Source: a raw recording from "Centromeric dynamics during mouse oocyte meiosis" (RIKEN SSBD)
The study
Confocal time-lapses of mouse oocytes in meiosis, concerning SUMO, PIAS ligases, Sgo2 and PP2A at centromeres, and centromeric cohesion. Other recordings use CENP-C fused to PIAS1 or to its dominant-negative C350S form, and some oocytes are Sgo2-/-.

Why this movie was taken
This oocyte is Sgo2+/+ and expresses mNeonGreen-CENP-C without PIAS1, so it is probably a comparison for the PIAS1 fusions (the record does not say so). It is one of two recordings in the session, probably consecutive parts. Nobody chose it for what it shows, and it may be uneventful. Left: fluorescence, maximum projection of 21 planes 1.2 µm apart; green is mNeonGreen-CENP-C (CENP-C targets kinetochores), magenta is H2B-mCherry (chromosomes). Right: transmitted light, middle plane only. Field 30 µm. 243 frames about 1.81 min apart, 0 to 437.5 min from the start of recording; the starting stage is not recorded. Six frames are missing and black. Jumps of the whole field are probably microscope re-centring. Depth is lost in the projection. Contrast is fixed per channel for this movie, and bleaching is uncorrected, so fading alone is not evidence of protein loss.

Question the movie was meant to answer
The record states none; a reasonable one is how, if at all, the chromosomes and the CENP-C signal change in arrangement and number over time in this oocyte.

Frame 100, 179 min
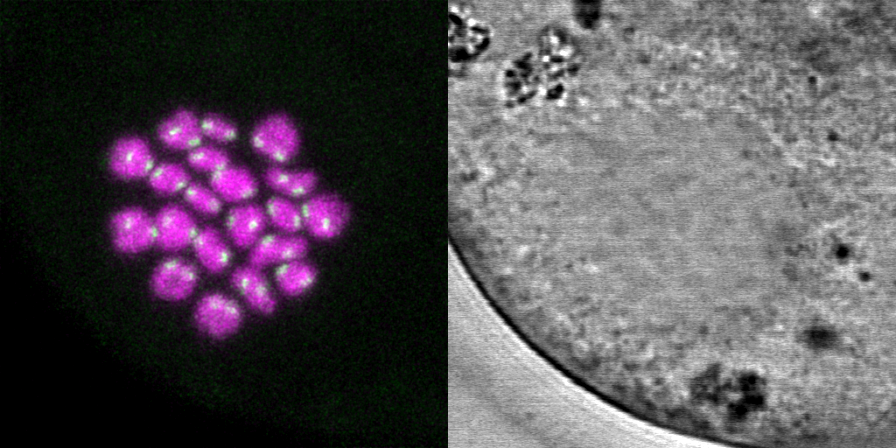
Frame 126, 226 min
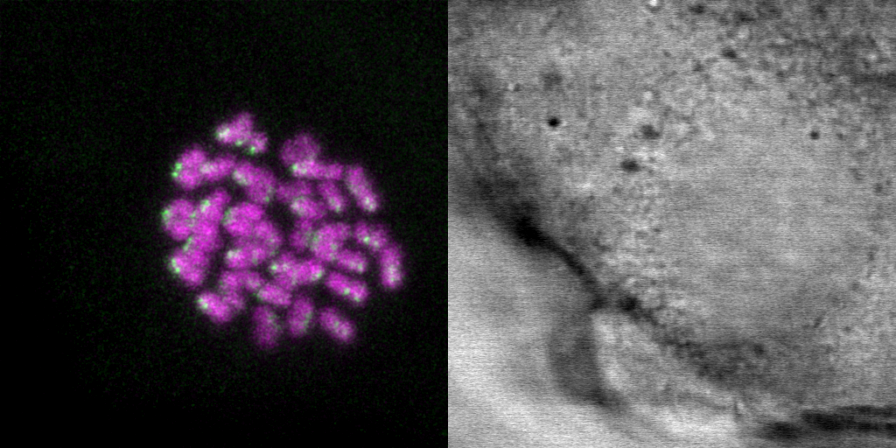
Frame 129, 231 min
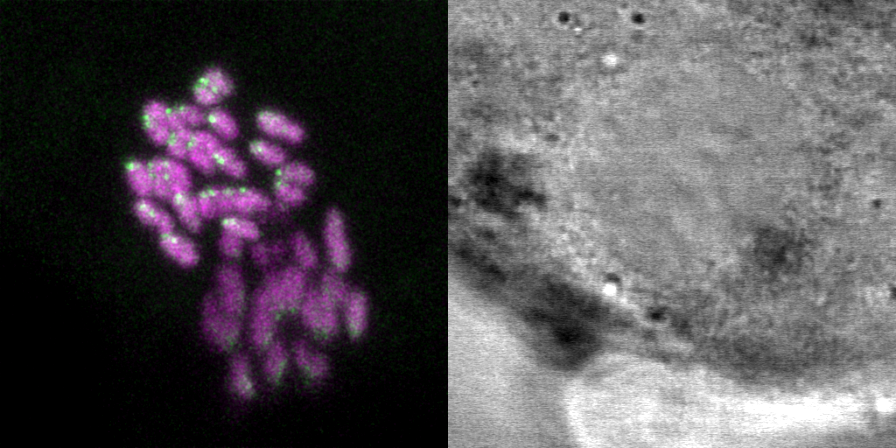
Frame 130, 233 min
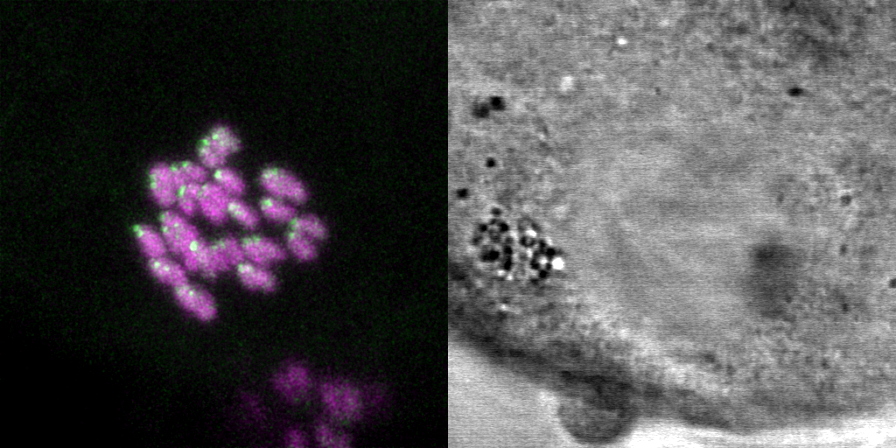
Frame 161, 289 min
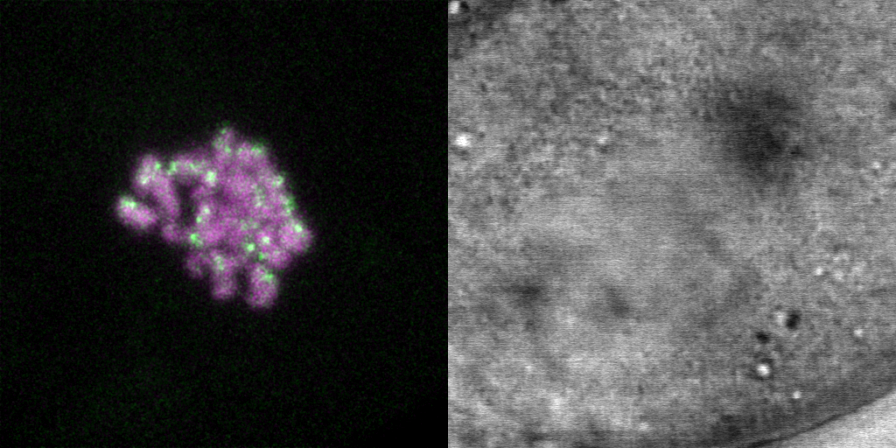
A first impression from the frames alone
CENP-C begins coating whole chromosomes as homologues separate and keeps accumulating between the divisions. Frames: before 221 min CENP-C is nearly confined to spots. Within minutes of homologue separation a haze appears along the arms, about doubled relative to H2B by 226 min and four to five times the metaphase I level at 265-285 min (earlier notes). H2B does not brighten, so bleaching, depth or H2B bleed-through cannot explain the ratio. Knowledge: CENP-C has DNA- and nucleosome-binding regions, and Cdk1 activity falls at anaphase. Inference: the onset at anaphase rather than later suggests a switch tied to APC/C activation, Cdk1 decline or phosphatase activity that lets surplus CENP-C bind general chromatin. The background does not mention this. Overexpression may create or exaggerate it.

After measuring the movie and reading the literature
Tagged CENP-C coats whole chromosomes between meiotic divisions
In all six mouse oocytes examined, an added fluorescent version of the centromere protein CENP-C became more abundant along whole chromosomes, relative to a histone marker, after the first meiotic division began, and fell again as the second was being set up; why, and whether the natural protein does this, was not tested.

What is missing comes first: nothing in this dataset perturbs Cdk1, the APC/C or a phosphatase, and there is no tag-only, low-level or endogenous CENP-C. The cause, and whether natural CENP-C behaves this way, are untested.

What is seen. At metaphase I the fluorescent CENP-C sits in paired kinetochore spots over a weak arm haze. Homologues first appear apart at frame 124; from 125 the arms brighten in green. Arm CENP-C relative to H2B rises from 0.16 (frame 123) to 0.30 (126), 0.40 (128) and a plateau near 0.62 (140-171), then falls to 0.22 by frame 186 as chromosomes spread for meiosis II. The fall was not in the first reader's account.

Could processing produce it? The files are maximum projections, smoothed and black-clipped, so exact folds are approximate, and crowding can inflate the plateau. But with both sets in view, total green rises 1.9x in the main movie and 2.2x in L6 while total H2B changes by 2% and 8%, and chromosomes are still apart then. Overlap, depth, bleaching and H2B bleed-through do not do that, nor do they reverse.

Repeats. By ratio, 6 of 6 oocytes show the rise and the fall: two with CENP-C, three with PIAS1(dn)-CENP-C, one Sgo2-/- with PIAS1-CENP-C. Raw arm green rises clearly in four, roughly doubles in a fifth (L5, from the plot), and hardly rises in the sixth (L8, 0.19 to 0.22), where falling H2B makes most of the ratio change. L3 rises unevenly. Onset against separation can be timed in three. The PIAS1 fusions already have arm signal in meiosis I, so the change there is 1.3- to 2.5-fold, not on-off.

Meaning. PIAS1 tethering is not needed (2 of 2 CENP-C oocytes), and Sgo2 was not needed in the one null oocyte. The simplest account is that M-phase phosphorylation limits binding of this fusion to general chromatin, relaxed from anaphase I until meiosis II. In another study of mouse oocytes, anaphase I coincides with near-complete Cdk1 inactivation (PMC6168559), so timing fits; Aurora or Plk1 would fit equally. Excess protein probably makes the coat visible.

Print. The record is silent and the source paper was not found, so it may show or mention this. The nearest paper opened, PMC8942963, reports CENP-C mobile in interphase and immobile in mitosis with Cdk1 favouring CENP-A binding, in chicken cells. What is left as new, from a limited search, is whole-arm coating between the meiotic divisions, with its onset and removal.

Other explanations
1. Optical artefact (depth, compaction, projection overlap, bleaching, bleed-through): cannot explain main or L6, where total green doubles at constant total H2B and then reverses; about 2% there. In L8 a fall of H2B explains most of the ratio rise, so L8 alone would not establish it.
2. Excess fusion protein revealing CENP-C's non-specific DNA/nucleosome affinity, gated by the cell cycle: not excluded, compatible with the best explanation; about 60% that excess is needed for a coat this bright.
3. The tag binds chromatin: untested, no tag-only movie; about 5%.
4. SUMO/PIAS1-dependent recruitment: seen with CENP-C alone (2 of 2), so PIAS1 tethering is not needed; seen by ratio in 3 of 3 dominant-negative fusions, so ligase activity at the fusion is probably not needed, but endogenous PIAS1 and other SUMO ligases are not ruled out; about 10%.
5. Sgo2-dependent: seen in 1 of 1 Sgo2-/- oocyte, carrying PIAS1-CENP-C, so not required there. Unmasking by arm-cohesin cleavage: disfavoured because the coat falls off in MII although arm cohesin is not expected to return (inference); about 8%.
6. New synthesis: a doubling in about 9-15 min makes it unlikely; about 3%.

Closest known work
Nearest opened: PMC8942963 (passages). In chicken DT40 cells GFP-CENP-C is mobile in interphase and immobile in mitosis, and Cdk1 phosphorylation favours CENP-A nucleosome binding (citing Watanabe 2019). Same: CENP-C's chromatin interaction changes with M phase. Different, and left as new: binding along whole arms, in mouse oocytes, between the two meiotic divisions, on at anaphase I and off at MII entry.
PMC6168559 (passages): Cdk1/cyclin B1 timing at anaphase I in mouse oocytes; same window, no CENP-C result in what was read.
PMC13679647 (passages): exogenous CENP-C in mouse oocytes; centromere binding and segregation; no interkinesis arm signal in what was read.
PMC7438335 (abstract only): BAF released from chromatin by phosphorylation and rebound after dephosphorylation at mitotic exit; same kind of switch, different protein and cell.
PMC4236741 (abstract only): CENP-C mislocalised on chromosomes when CENP-A is overexpressed; different cause, no cell-cycle gating.
PMC10721191 (abstract only): dynamic prophase CENP-C in Drosophila oocytes; different stage.
PMC6891089, tried from memory as Watanabe 2019, was not in the open collection.

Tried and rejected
Polar-body versus oocyte sets as a test of chromosome-intrinsic against cytoplasmic control: the two anaphase sets rise equally in the Sgo2-/- movie (frame 62, 0.74 and 0.74; frame 64, 0.96 and 0.92), but in the main movie the polar-body set at frame 130, partly out of field and deep, reads 0.20 against 0.46, and L6 frame 187 0.22 against 0.37; depth and edge effects make these unusable. Later in the Sgo2-/- movie the compact polar body reads slightly higher (0.52 against about 0.3, frame 240), also confounded by crowding. Cytosolic depletion as mass balance: too weak because of re-centring. The two 3-frame movies were not opened.

